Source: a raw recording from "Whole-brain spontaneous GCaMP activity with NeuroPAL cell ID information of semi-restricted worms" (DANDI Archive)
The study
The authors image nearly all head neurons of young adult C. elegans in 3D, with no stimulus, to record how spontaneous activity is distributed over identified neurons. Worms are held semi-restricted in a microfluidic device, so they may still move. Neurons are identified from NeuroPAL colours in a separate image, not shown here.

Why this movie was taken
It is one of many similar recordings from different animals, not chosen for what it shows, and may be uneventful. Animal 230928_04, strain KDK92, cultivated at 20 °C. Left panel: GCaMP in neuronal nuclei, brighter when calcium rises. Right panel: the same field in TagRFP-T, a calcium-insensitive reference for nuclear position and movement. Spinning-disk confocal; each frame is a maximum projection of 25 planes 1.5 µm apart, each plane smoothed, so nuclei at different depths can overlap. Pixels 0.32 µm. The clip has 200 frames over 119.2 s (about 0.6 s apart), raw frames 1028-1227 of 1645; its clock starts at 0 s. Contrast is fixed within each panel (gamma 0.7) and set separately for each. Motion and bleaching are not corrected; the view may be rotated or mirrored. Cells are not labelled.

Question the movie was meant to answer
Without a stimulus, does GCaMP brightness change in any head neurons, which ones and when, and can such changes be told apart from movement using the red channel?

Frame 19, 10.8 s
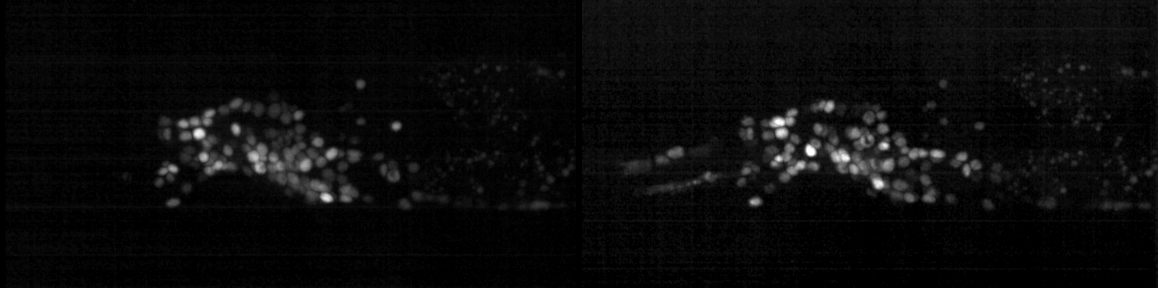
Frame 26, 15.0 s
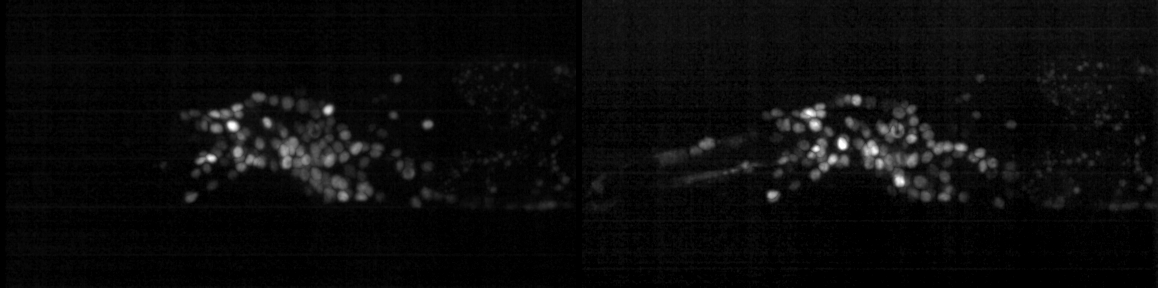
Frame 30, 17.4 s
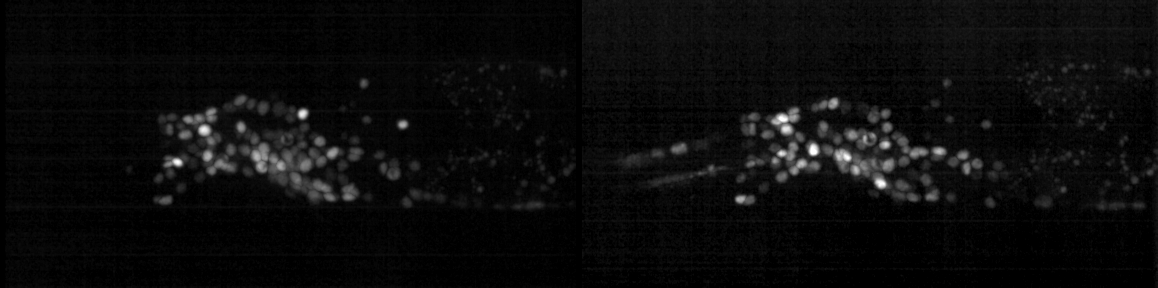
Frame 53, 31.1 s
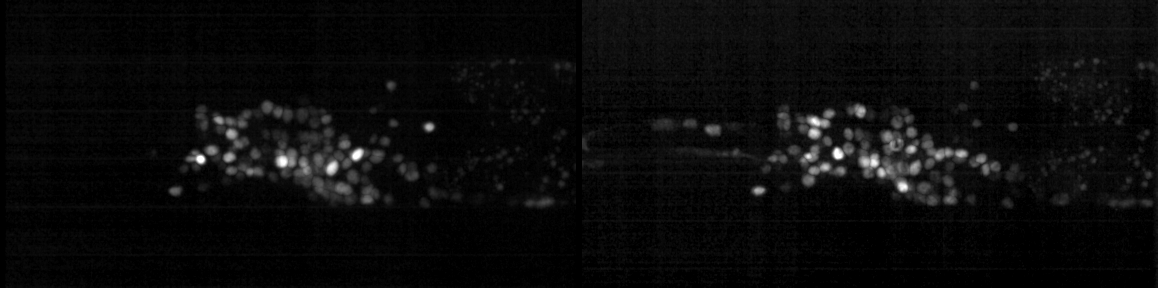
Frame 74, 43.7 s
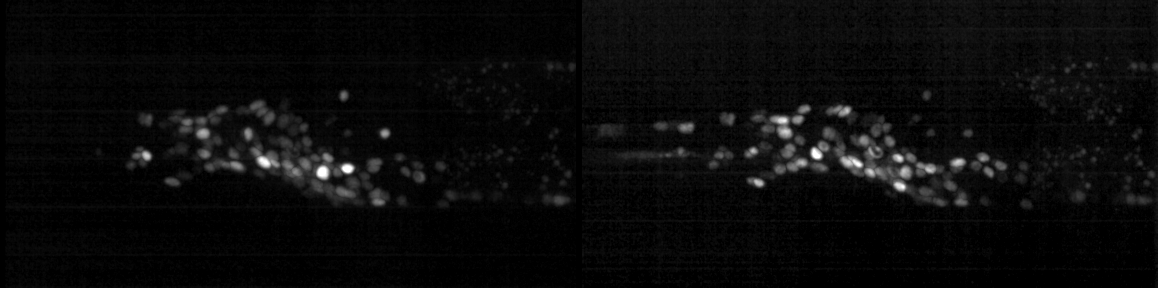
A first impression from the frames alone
The upper-rear neuron's calcium follows nose bending toward the lower side in all three episodes. Seen: the upper-rear neuron is bright near 13-19, 49-62 and 105-115 s. The nose-directed processes tilt toward the lower side in nearly the same windows: about 10-21, 45-61 and 103-112 s. Each rise starts one to a few seconds after the tilt appears, and each fall comes around the time the processes level out. They are level at 23-43 s and 64-86 s, when this neuron is dim. The notes linked this cell to turns noseward, but head curvature fits better: it was quiet during the sheared advances near 35-39 and 74-77 s, when the head stayed straight. Established: some C. elegans head motor neurons and interneurons carry head-bend signals. Inference: this cell may report or sustain bending to one side. The lag could be proprioceptive feedback or only GCaMP and nuclear-calcium delay. Three episodes in one animal, and bending also overlaps a forward-like state, so the two are partly confounded.

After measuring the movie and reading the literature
A dorsal head neuron lights during ventral head bends
In one unstimulated worm, one nerve cell at the upper rear of the head cluster brightened about four-fold after each of three head bends toward the apparent belly side, which resembles an already described class of ventral-bending neurons but could equally reflect the activity of a larger group of cells.

Said first: the tests that would name this cell or its cause (NeuroPAL colours, imposed bending, the other 1445 frames) could not be run, and one that could came out against the first reader. Front-group activity predicts the cell as well as head curvature does (r=0.90 against 0.89; partial correlations 0.62 and 0.58).

The observation itself is real. With every frame aligned on the calcium-insensitive red channel, one nucleus at the upper rear of the head ganglia brightens three times. Its green-to-red ratio rises about four-fold, from roughly 0.5 to 2.2-2.5, while red changes 1.4-fold. The processes running to the nose lie level, then dip 16-18 degrees to the lower side three times. All three strong tilts are followed by a rise and all three rises follow a tilt. The correlation, 0.89 at a 2.4-3 s lag, beats the best chance value of 0.66 when shifted tilts are allowed to choose among 49 nuclei. Three episodes in one animal keep this modest.

Two details change. Calcium begins to fall about 2-3.5 s before the head levels, not with it. And the cell is one of many: 13 of 49 nuclei correlate above 0.5 with tilt. Relative to two antiphase central nuclei, bending is the better predictor (partial 0.76), and the cell stays dim while those decline with a straight head. Relative to the front group it is not.

Feedback from posture is untested. The lag fits slow nuclear GCaMP (established knowledge), a 4.5 s leaky integral of tilt fits at r=0.94, and the early fall is at least as compatible with a motor command (inference).

The lower side is probably ventral, as the cord-like row of nuclei leaves there. A dorsal soma active in ventral bends is what SMDV is reported to be (PMC6010301; PMC7014571), with RIV and RMDV also favouring ventral turns (PMC13246447). I put a known ventral-bend class at 0.65, SMDV at 0.4.

In five other animals, one upper-rear nucleus exceeds the chance maximum (0.78 against 0.69), though one of its two rises lacks a tilt; another is marginal (0.61 against 0.60; four of five tilts followed by a rise); three give no usable match. These are not shown to be the same cell.

The dataset has no publication. What remains is an ordinary, probably known case of ventral-bend coding in an unidentified cell, entangled with brain state.

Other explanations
(a) State/ensemble neuron: the cell follows a group active between A/C-high states, and bending is another output of that state. For: front mean r=0.90 at 3.0 s, partial 0.62 given tilt; A/C r=-0.81; 13 of 49 nuclei above 0.5. Against: tilt still adds (partial 0.58 given front mean, 0.76 given A/C); the cell stays dim while A/C decline with a straight head until the tilt. About 0.3, and overlapping with the best explanation because bend motor neurons belong to such ensembles. 
(b) Proprioceptive feedback as sole cause. For: calcium lags by 1-4 s; leaky integral of tilt fits r=0.94, tau 4.5 s; SMD responds to imposed bending (PMC6010301). Against: slow nuclear GCaMP gives the same lag; falls begin 2-3.5 s before levelling, most clearly in episode 1 where tilt is unchanged. Not separable here; about 0.15, conditional on a bend signal. 
(c) Artefact of motion, focus, overlap or registration: red changes 1.4-fold against 4-6-fold green; a smaller ROI gives the same r=0.89. Below 0.03. 
(d) Another dorsal neuron such as RID or ALA (positions from established knowledge): about 0.1.

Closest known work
Nearest: PMC6010301 (opened, passages read): SMDV calcium rises during ventral and falls during dorsal head bending; SMDV somata dorsal; SMD responds to imposed bending in unc-54 worms. Same: dorsal soma, rise with bend to one (apparently ventral) side. Differs: identified cells, freely moving, correlation measured at zero lag, fast undulations rather than 10-17 s held bends. 
PMC7014571 (opened, passages read): SMDV peaks on ventral bends in forward crawling; SMD activity fluctuates about ten times slower in immobilised worms, which may explain slow episodes here. 
PMC13246447 (opened, passages read): SMDV, RMDV and RIV more active in ventral turns; curvature encoded by SMDV in 77% and RIV in 67% of datasets. 
PMC13661047 (opened, passages read): antiphase SMDV and SMDD clusters in chip-restrained worms; no head posture in the passages read. 
PMC6325537 (opened, passages read): chip with free head, RIA compartments; a different neuron. 
PMC8439659 (not opened, abstract): curvature decoded from population activity. 
Left as new: nothing demonstrated; only held, slow bends in a semi-restricted worm, with an unidentified cell.

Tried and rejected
First registration run gave no output; redone in a cropped box. Uniqueness of the cell rejected (13 of 49 nuclei above r=0.5). "Curvature fits better than state" not supported once the front group is the covariate. "Falls at levelling" corrected: falls start about 2-3.5 s earlier. The printed episode-1 tilt end of 44.9 s in a check is a window overlap; a check gives 20.4 s. My first single-cell shift null (95th percentile 0.15) was too lenient and is replaced by the selection-corrected null (maximum 0.66). My earlier "2 of 5" repeat is lowered to 1 plus 1 marginal. Edge hits in other movies with amplitudes 40-200 rejected as near-zero red or lost tracking. Projection: overlap along depth cannot be fully excluded, but an isolated round nucleus with a steady red counterpart and an ROI-independent result make it unlikely. Excerpt: 200 of 1645 frames; a chance run of three matches is possible.

